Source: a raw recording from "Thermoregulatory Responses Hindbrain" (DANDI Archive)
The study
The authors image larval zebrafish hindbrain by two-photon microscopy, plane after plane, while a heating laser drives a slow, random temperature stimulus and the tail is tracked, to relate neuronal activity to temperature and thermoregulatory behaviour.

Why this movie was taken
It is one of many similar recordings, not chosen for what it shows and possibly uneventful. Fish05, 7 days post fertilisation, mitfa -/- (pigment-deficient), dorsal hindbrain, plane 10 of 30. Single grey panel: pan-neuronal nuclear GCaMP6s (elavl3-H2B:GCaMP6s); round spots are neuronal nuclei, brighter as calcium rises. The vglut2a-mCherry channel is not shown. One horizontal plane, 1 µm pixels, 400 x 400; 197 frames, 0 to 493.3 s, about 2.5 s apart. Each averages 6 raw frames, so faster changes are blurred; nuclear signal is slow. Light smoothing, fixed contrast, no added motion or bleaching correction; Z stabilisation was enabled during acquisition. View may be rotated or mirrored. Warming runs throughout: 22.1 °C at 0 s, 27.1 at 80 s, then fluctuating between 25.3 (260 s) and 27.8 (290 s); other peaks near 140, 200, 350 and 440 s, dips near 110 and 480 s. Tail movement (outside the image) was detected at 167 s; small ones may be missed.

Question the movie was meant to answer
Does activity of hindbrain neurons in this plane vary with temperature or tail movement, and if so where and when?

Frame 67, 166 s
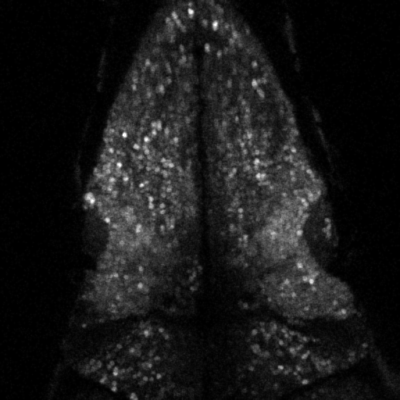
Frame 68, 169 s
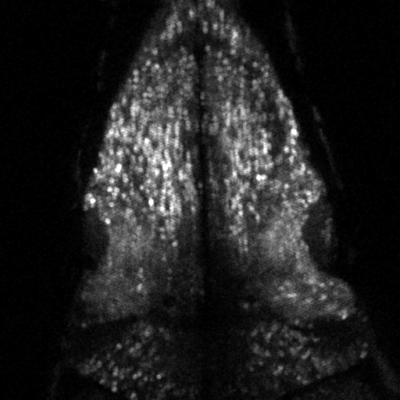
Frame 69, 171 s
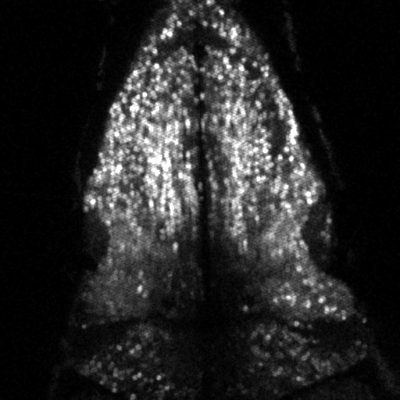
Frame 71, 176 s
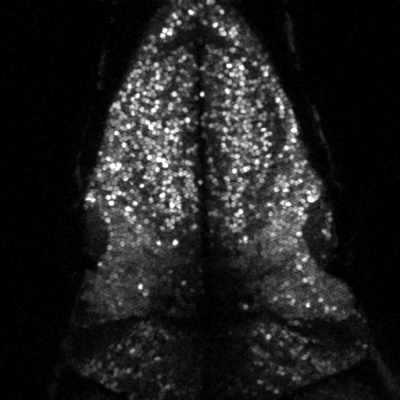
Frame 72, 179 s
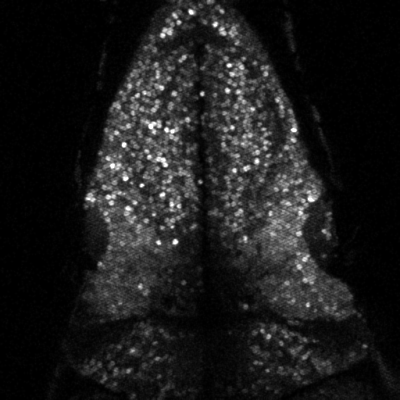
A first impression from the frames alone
Lateral medullary populations fire on one side at a time, mostly without a burst, and the side changes between bouts. Seen: lateral nuclei brighten on the tight cluster's side (about 108, 156, 375 and 438 s) and on the opposite side (about 146, 350, 423 and 468 s), with few matching cells across the midline. They do so in warm and cool periods. The sheets also show that same-side bouts differ in extent: the 108-111 s bout reaches inward toward the column, the 154 s bout involves few cells near the rostral margin, and the 375 s bout is a patch plus a row. Known: larval hindbrain turning circuits alternate between sides, usually faster than these intervals. Inference: a slow lateralised network that recruits variable subsets without an overt swim, such as a turn-bias circuit, subthreshold motor activity or one-sided sensory input. Strict alternation rests on eight bouts chosen by eye.

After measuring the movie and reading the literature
One-sided hindbrain flickers, alternation not shown
In one larval zebrafish, six or seven brief events lit up small groups of nerve cells on only one side of the hindbrain with no recorded tail movement, but they did not demonstrably take turns, their cause is untested, and five other fish gave only one similar weak event.

The cause of these events is untested: no raw tail angle, eye or fin record, motor-nerve recording or neighbouring plane was available. The claim that the sides alternate also failed on an automatic event list.

What is seen is narrower. In one fish, seven brief events occur between 335 and 468 s in mirror-image lateral fields of the medulla, in the order left, right, left, left, right, left, right. About 8-14 nuclei brighten on one side, with 0-4 opposite. All seven are asymmetric at p<0.05, four of seven after Bonferroni correction, and six of seven under a strict single-frame rule. Shuffled side labels give 0.08. Because that shuffle also breaks up local clusters, I split the same cells front from back: none of six events divided that way.

Three of the reader's eight bouts fail. At 108 s both lateral fields respond, with a left bias in medial cells. At 146 s the sides are equal, and 156 s is weak. The detector adds 335 and 360 s. The reader's list alternates perfectly (p=0.029), but the automatic list has five switches of six (p=0.20). The sides correlate positively, and sliding one side's trace gives 5.7 one-sided events against six observed. Rare independent events are enough. Same-side membership overlaps above chance in three of nine pairs.

Could the imaging have made this? Each frame averages six raw frames and the nuclear signal is slow, so left-right order within about 2.5 s is lost; a fast alternation would look bilateral. Averaging cannot make one side bright alone. A single plane misses active cells above or below, so 'one-sided' holds only for this plane, and a rolled brain samples different depths on each side. There was no projection. A bilateral brightness mode exists, cerebellar brightness moves by up to 2.7%, and small shifts at 335 and 375 s exceed the quiet range; yet left-right brightness differences are ordinary in all seven.

Five other fish gave no repeating pattern and one weak event in Fish19. Three had little quiet time.

My leading inference, at about 35%, is weak one-sided motor or premotor activity; sensory input follows at 30%. Sharing cells with the swim burst is poor evidence (47 of 50 recruited, 50 of 62 others, p=0.051), and medial columns are nearly silent. Temperature shows no relation.

The nearest opened paper, PMC4841782, maps ipsilateral hindbrain activity to turns; PMC8260785 does so for saccades. What remains new is modest: sparse lateral events without a recorded swim or demonstrated antiphase, in one fish.

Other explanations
1) One-sided sensory input (octavolateral, trigeminal, vagal or fin targets), about 30%. For: lateral dorsal position, quick onset, little medial recruitment. Against: no recorded one-sided stimulus; region inferred from position only.
2) Spontaneous local assemblies with neither input nor movement, about 20%. For: variable membership; no temperature relation (level p=0.28, slope p=0.90). Against: cannot be separated from 1 or the motor reading.
3) Alternating turn/gaze oscillator (ARTR/HBO), about 8%. For: segregated sides; the reader's own list alternates (p=0.029); saccade cells reach dorsal r5-6 and r7-8. Against: automatic list p=0.20, positive left-right correlation, long silences, position apparently caudal to r2-3.
4) Motion, depth or roll artefact, about 5%. For: a real whole-field mode, small shifts above the quiet range at 335 and 375 s, cerebellar changes up to 2.7%. Against: all left-right brightness differences are ordinary, and no front/back event appears.
5) Other or mixed causes, about 2%.

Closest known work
Nearest opened: PMC4841782 (Dunn et al. 2016; passages). Same: hindbrain groups tuned to left or right, mostly ipsilateral, in r2-3, diffuse r4-6 and inferior olive, in nuclear-indicator fish too. Differs: defined by correlation with fictive turns. Left as new: sparse lateral-medulla events without a recorded swim and without demonstrated antiphase.
PMC5608914 (phototaxis/HBO; passages): left-right self-oscillation, period 19.9 +/- 4.8 s, a few r4-7 cells join. Differs: regular oscillation.
PMC10171858 (ARTR data-driven model; passages): left-right persistence modulated by temperature, 18-33 C. Our events show no temperature relation and no proven alternation.
PMC8260785 (spontaneous-saccade map; passages): ipsiversive burst and tonic cells, including dorsal r5-6 and r7-8. Same: one-sided activity without swimming is expected. Differs: tied to measured eye movements.
PMC12262466 (lateral-line central map; opened, only 2,887 characters available): evoked flow coding in the medial octavolateralis nuclei.
PMC7607007 (pectoral-fin sensory cells; not opened, abstract): hindbrain somas in r7/8, dorsolateral to the fin motor pool; anatomy only.

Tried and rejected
Alternation: not significant on the automatic list, though significant on the reader's. Antiphase (16, 21): opposite sign. Movement, focus, roll (7 failed, rerun as 8; 36): not sufficient. Temperature (8, 36): no relation to level or slope. PCA (6): PC1 whole-field, PC2 dominated by 108 s, so cell-level events were used. Stricter mirrored-window scan (33): in the main movie it found 335-337, 350, 360, 420-423 and 468 s (5 of 7 events), missed 375 and 438 s, and had 0-2 label-shuffle frames; no hits in five other movies. Front/back split as a control for local clustering (36): 0 of 6.

